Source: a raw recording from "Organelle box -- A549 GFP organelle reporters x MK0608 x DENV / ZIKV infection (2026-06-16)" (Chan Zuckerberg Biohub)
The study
Live A549 human lung adenocarcinoma cells carry one GFP organelle marker and one mCherry virus reporter. Wells combine MK-0608, an inhibitor of viral genome replication, or its solvent DMSO with no infection or with the virus matching the reporter. The collection allows these conditions to be compared.

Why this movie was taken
It is one of nine fields of well A6, uninfected with DMSO, a control for the Zika and MK-0608 wells. Fields of one well may overlap and are not independent replicates. Top left: GFP-G3BP1, a stress granule marker (maximum projection, perhaps not the cells' whole depth). Top right: label-free phase, one plane. Bottom left: mCherry pAL17, a ZIKV translocation sensor; from general knowledge, such sensors are anchored in the endoplasmic reticulum and move into the nucleus once cut by the viral protease. Bottom right: merge, GFP green, mCherry magenta. Spinning-disk confocal, 0.353 µm per pixel; four frames, at 0, 6, 12 and 18 h after the first. Cells can move, divide or detach unseen between frames. Fluorescence has fixed contrast and gamma 0.7; the brightest parts can saturate. Bleaching, drift and focus are uncorrected.

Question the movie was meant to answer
Without virus or drug, how are G3BP1 and the sensor distributed, and do they or the cells change over 18 h?

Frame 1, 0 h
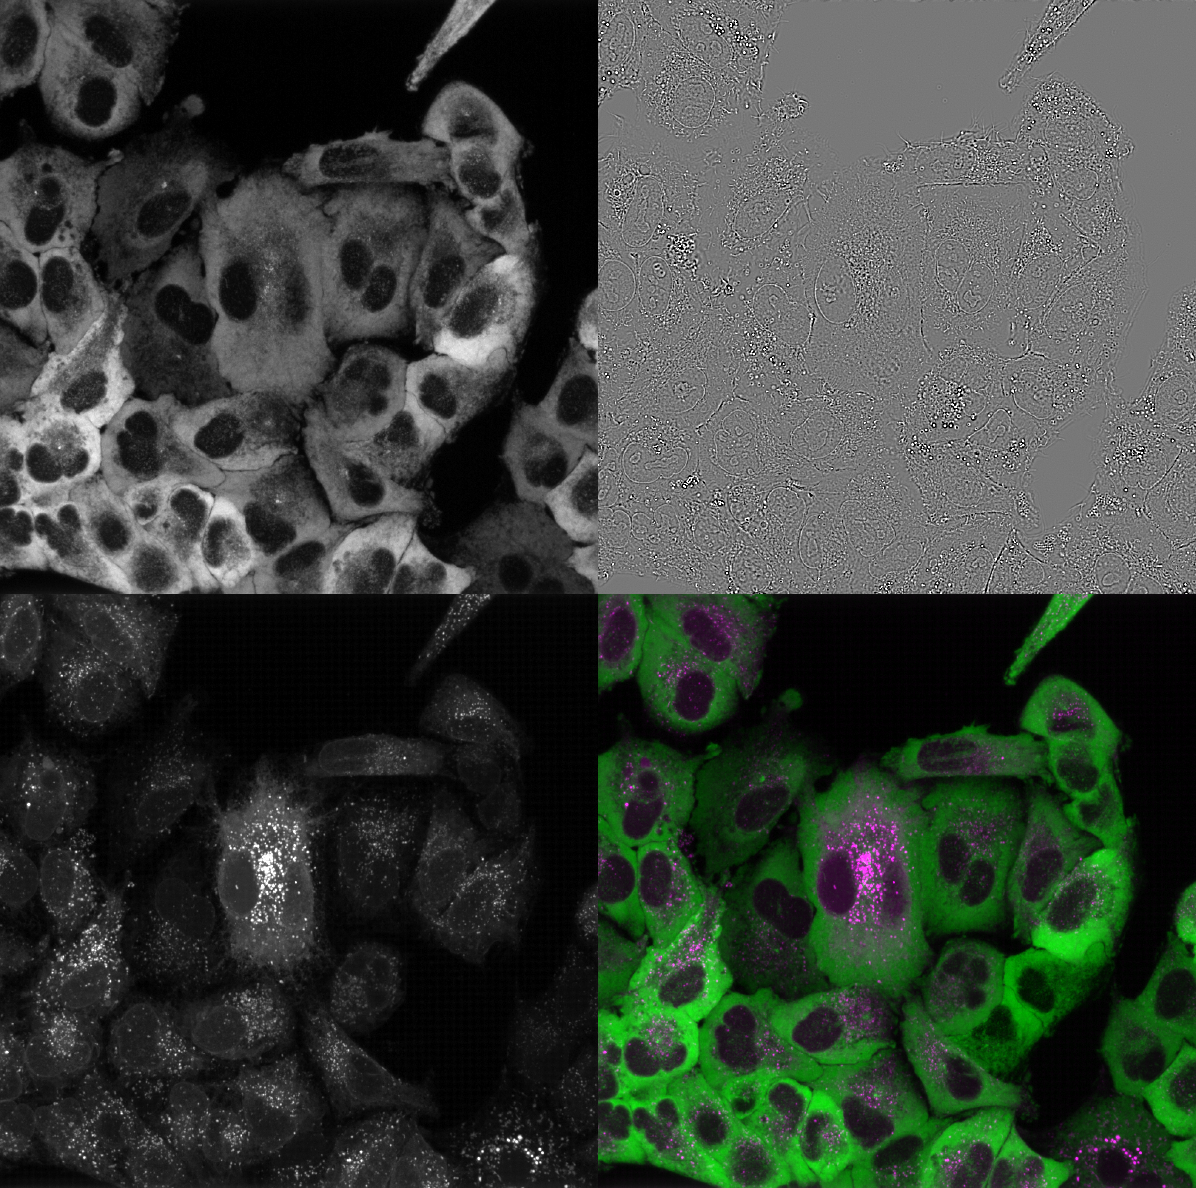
These A549 cells, an epithelial line from human lung adenocarcinoma, show no stress-granule response at the start: GFP-G3BP1 is spread through the cytoplasm and left out of the nuclei. G3BP1 is an RNA-binding protein. From other work, when stress stalls translation, it binds the released mRNA and condenses with it into stress granules, a response that Zika virus can suppress (PMC6613768). Here a few cells hold one or two tiny G3BP1 dots beside the nucleus, and the brightest sensor cell has a swarm of fine, faint specks between its nuclei that do not coincide with the sensor puncta. No cell has a field of bright granules. Brightness differs severalfold between neighbours, probably from unequal reporter expression.

The sensor should stay tethered to the ER until the Zika protease cuts it, so this uninfected well shows its uncut behaviour. It gives a faint cytoplasmic haze, some nuclear rims and many perinuclear puncta, densest between the two nuclei of one large, apparently binucleate cell. The puncta are probably lysosomes, where mCherry stays fluorescent (PMC3931630), though sensor aggregates are possible. Nuclei do not stand out above cytoplasm in the sensor channel, at about three quarters of its level; their tint in the merge mostly reflects missing G3BP1, so it is not evidence of cleavage.

The cells form a cohesive sheet with open substrate beside it, leaving room to spread, migrate and divide. The next 18 h test whether both distributions hold without virus or drug.

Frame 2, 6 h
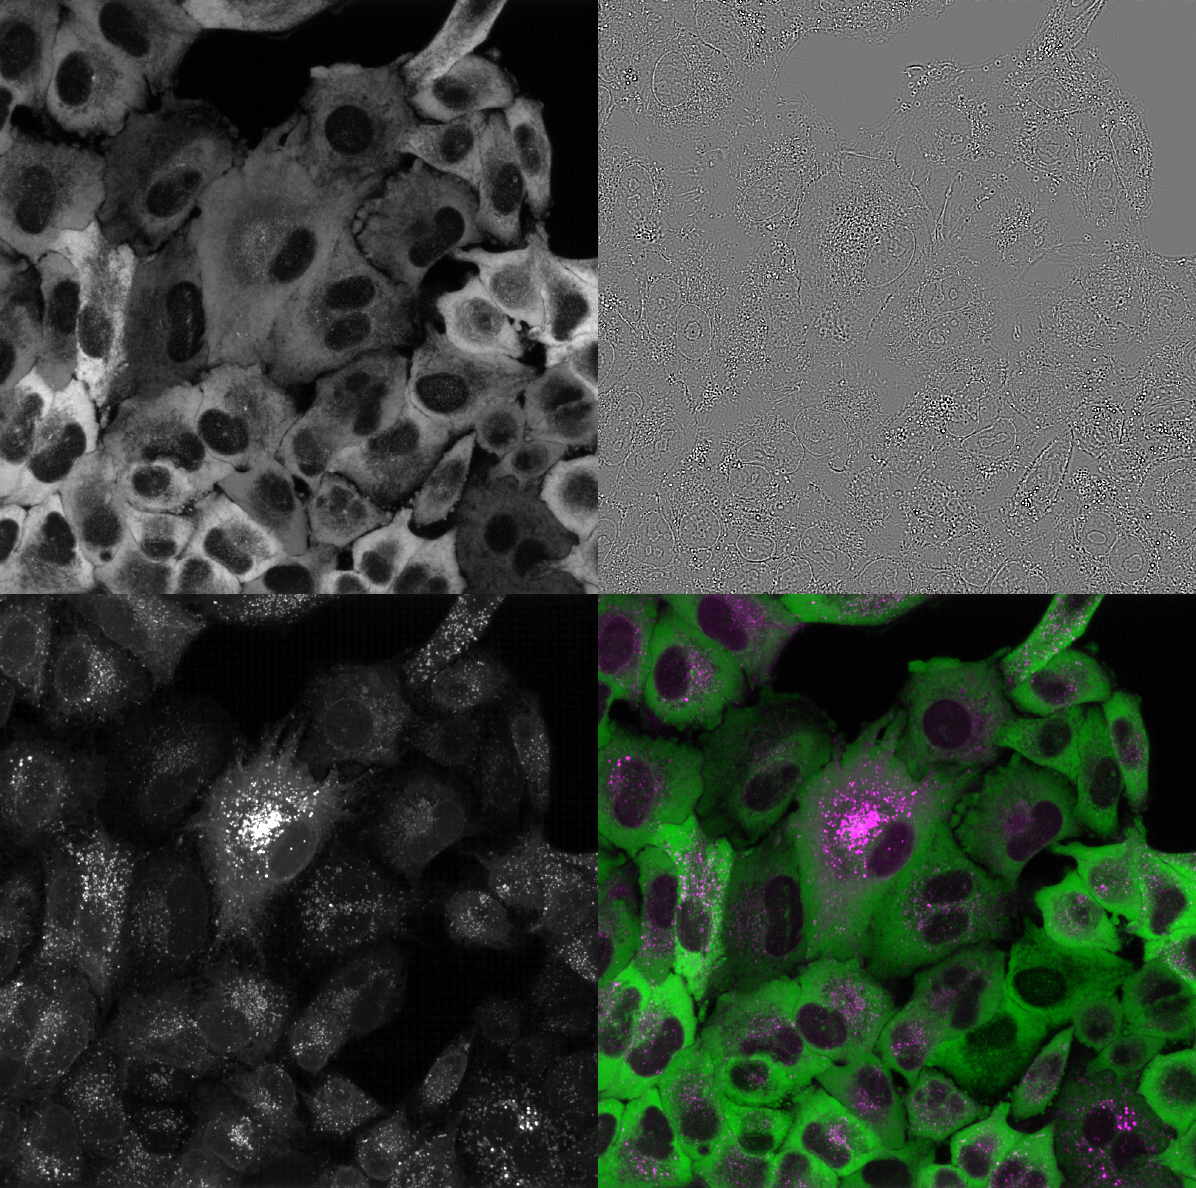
The sheet is spreading and rearranging into free space; cell-covered area rises from about 72% to 84% of the field. Cells now bridge much of the gap that separated the main sheet from its right-hand neighbours, and at the upper margin the thin, spindle-shaped cell has made contact with the sheet. An elongated edge cell has probably flattened out there. Ragged, fan-like edges on some cells suggest actin-driven protrusion. Division probably adds cells: near one strongly G3BP1-positive edge cell's former place lie two smaller, rounded, equally bright cells side by side, with sensor puncta clustered where they face each other, as in new daughters. No clear mitotic figure is visible, and six-hour gaps prevent secure lineage tracing.

G3BP1 remains diffuse and cytoplasmic, with no field of granules, so this reorganisation does not bring a visible stress-granule response. The sensor also keeps its uncut pattern: puncta persist and nuclei do not fill with mCherry. In the brightest sensor cell, puncta now cluster beside the nucleus, as lysosomes gathered near the microtubule-organising centre would, though aggregates could do the same. Only one of that cell's two nuclei is now clear; the other may lie beneath the puncta, where G3BP1 is thinned.

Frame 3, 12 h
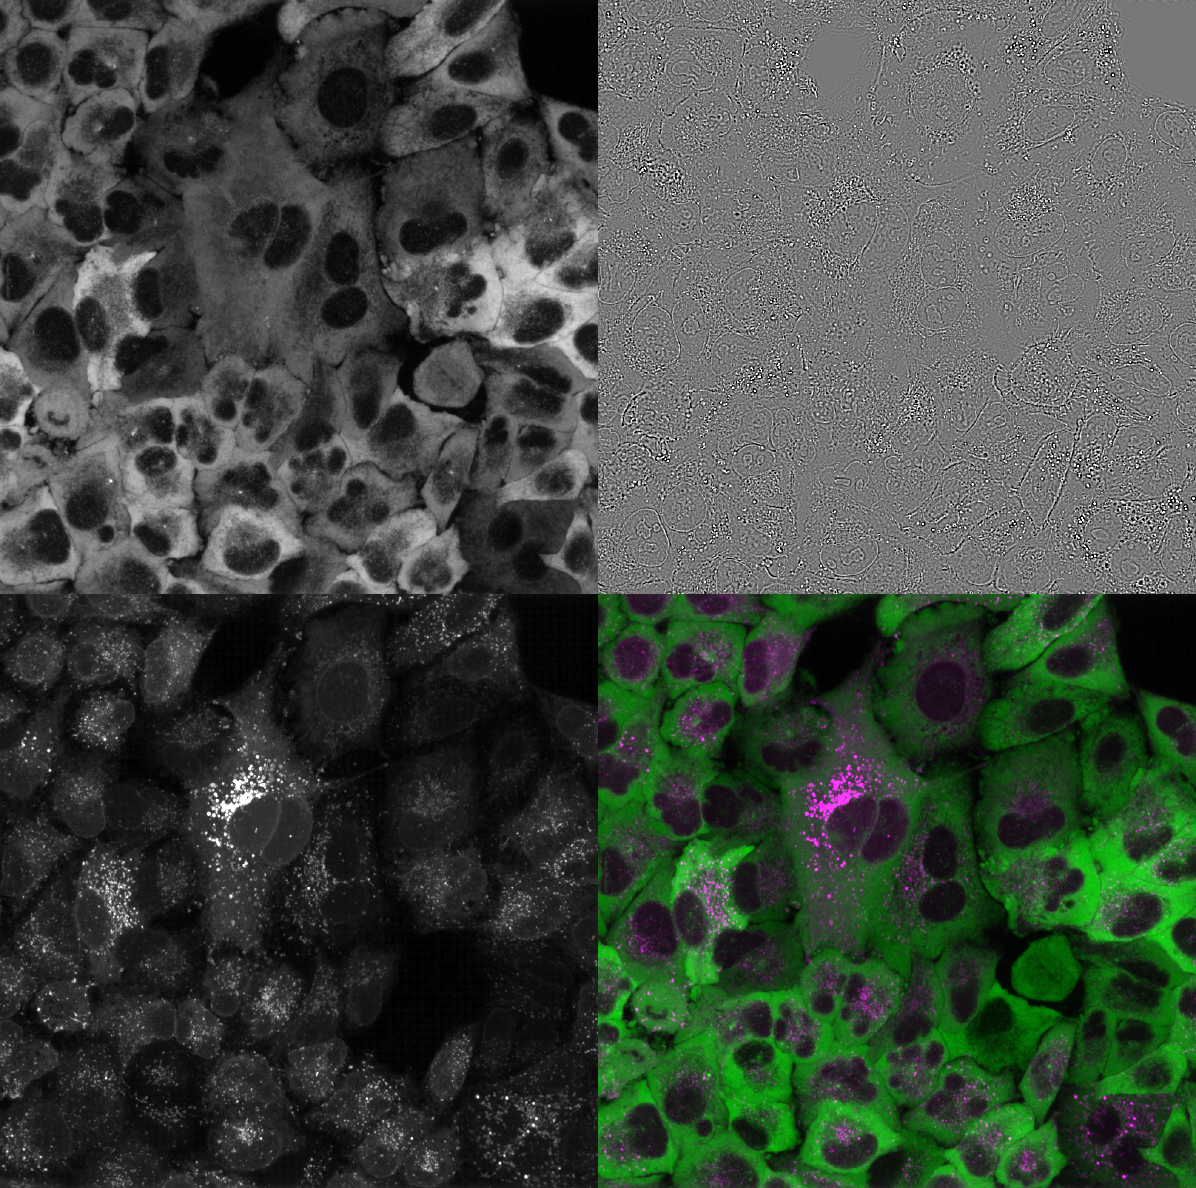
The sheet keeps closing free space, now covering about 91% of the field, and some of its cells are in mitosis. Near the left edge, a rounded cell excludes G3BP1 from a curved bar, as condensed chromosomes would, and a smaller cell just below it holds a similar bar. Right of centre, a compact cell has G3BP1 throughout, no clear nucleus and a faint straight band across its middle. That fits mitotic rounding after nuclear-envelope breakdown, with the chromosome plate seen edge-on. This cell belongs to a small group with no visible sensor.

More nuclei now look lobed or fragmented, especially in the crowded lower sheet: roughly one in six is fragmented, against about one in twenty earlier. Faulty chromosome segregation could cause this; overlapping nuclei may account for some. Imaging stress is not needed to explain such shapes, because other fields of this experiment contain them in their first frame. The control cells are therefore not unchanged, even without virus or drug.

G3BP1 still forms only isolated dots. Sensor puncta remain perinuclear, and no nucleus clearly fills with mCherry. The brightest sensor cell shows two abutting, rimmed nuclei, as expected if it is binucleate.

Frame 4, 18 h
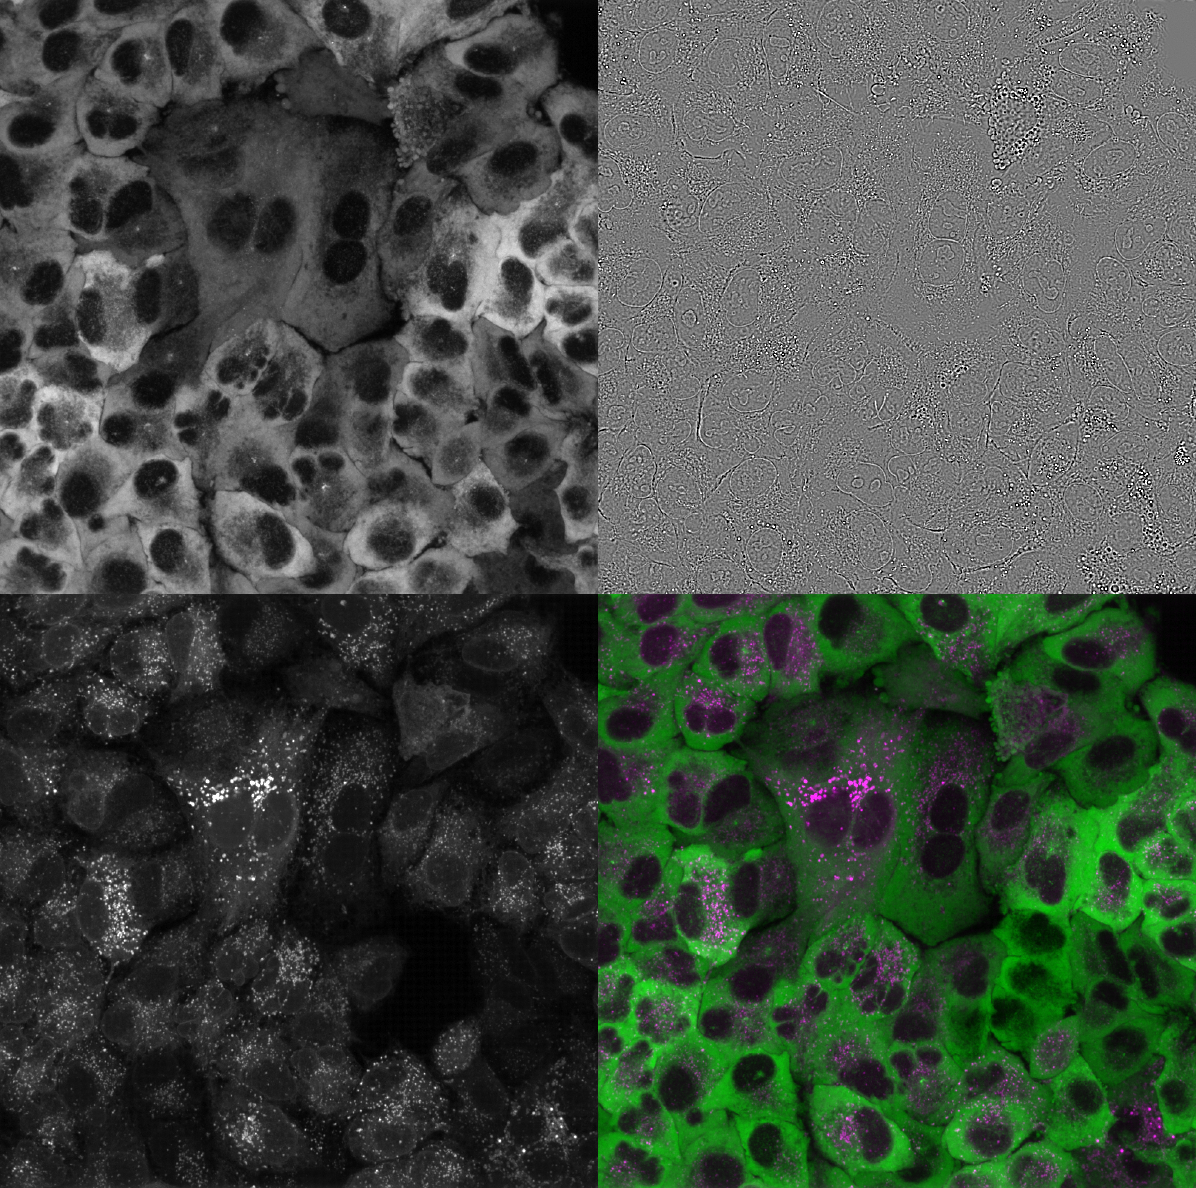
The control sheet is now close to confluent, covering about 95% of the field. G3BP1-positive cells have filled the upper gap. Where a large flat cell stood at 12 h, a thin low-G3BP1 territory without a visible nucleus remains; that cell's fate is unseen. The compact cell has gone. Its sensor-negative group, two cells in each earlier frame, now has three nucleated members, so it probably divided, though the interval hides the link.

Near the upper right, one cell has a knobbly, blebbed side and coarse phase texture. It may be dying or retracting its edge; late mitosis is less likely, because a rimmed interphase nucleus seems to lie in the same sensor-bright territory.

Multilobed nuclei persist at about the 12 h frequency, including two fragmented clusters in neighbouring territories of the lower sheet. The brightest sensor cell keeps its paired nuclei, and its neighbour has shown two nuclei in every frame since 0 h, fitting earlier failed cytokinesis or fusion.

G3BP1 remains cytoplasmic, with occasional juxtanuclear dots but no granule fields. Sensor puncta have redistributed into an arc over the paired nuclei, without clear nuclear filling. Some G3BP1-positive cells lack visible sensor, so they cannot test cleavage. Over 18 h, both baseline distributions hold while the cells crowd, move and change nuclear shape.

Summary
These A549 cells behave as a growing epithelial sheet. At 0 h it borders open substrate and covers about 72% of the field; by 6 h cells with ragged, probably actin-driven edges bridge much of the gap, and by 18 h coverage is about 95%. Division contributes: at 6 h a compact, bright pair near one bright cell's former place resembles new daughters, and at 12 h two cells hold chromosome-like bars. A compact 12 h cell with a faint plate is gone by 18 h, when its sensor-negative group has grown from two cells to three, though lineage is unproven.

G3BP1 condenses with stalled mRNA during stress, as known from other work. Here it stays diffuse, cytoplasmic and largely outside nuclei at all four times, with only occasional dots and faint specks. The sensor, expected to remain ER-tethered without viral protease, shows faint haze, nuclear rims and perinuclear puncta, probably lysosomal. In the brightest cell these puncta lie between the paired nuclei at 0 h, cluster beside one visible nucleus at 6 h and curve over both by 18 h. Lobed nuclei, some present at 0 h, become conspicuous by 12 h.

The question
The movie answers partly. In all four frames G3BP1 is diffuse in the cytoplasm without granule fields, and the sensor is cytoplasmic and punctate; its nuclear level stays near three quarters of the cytoplasmic level. In one Zika-infected field of the same experiment, by contrast, many nuclei fill with sensor and bright G3BP1 foci multiply by 12 h, so such changes would have been visible here. Both patterns hold, although puncta move within cells and overall sensor brightness rises by about a quarter, with a similar rise in two sister control fields. The cells do change: they spread and crowd (0 to 18 h), divide (mitoses at 12 h) and show more lobed nuclei (12 and 18 h); one may be dying or retracting at 18 h. Six-hour gaps could miss brief granules, sensor-dark cells cannot report cleavage, and the ER was not marked. This is one field, so it supplies a baseline, not an effect.

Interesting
1. Nuclei become more lobed or fragmented, mainly in the crowded lower sheet: clearly fragmented ones rise from about 3 of 65 (0 and 6 h) to 16 of 90 (12 and 18 h). Segregation errors or crowding could cause this. Phototoxicity is not required, since other fields show such nuclei in their first frame. I am fairly sure of the shapes, but less sure of the increase because cells enter the field and overlap. A DNA and lamin marker, frequent imaging and unilluminated wells would test it.

2. Two large central cells keep paired nuclei, suggesting stable binucleation by failed cytokinesis or fusion; one shows both nuclei in every frame. In the brightest cell, the shifting puncta may follow a moving microtubule-organising centre. Binucleation is likely; the mechanism is a guess. Membrane, lysosome and centrosome markers with z-stacks, plus mixed-colour cultures for fusion, would test these ideas.

3. Adjacent G3BP1-positive cells right of centre lack visible sensor from 0 to 18 h, possibly a clone that lost or silenced it. Their sensor signal is at background, and the probable daughters at 18 h are also dark, so the state seems heritable; clonality is uncertain. Sorting these cells and measuring sensor DNA and mRNA would separate loss from silencing; barcoding would test clonality.

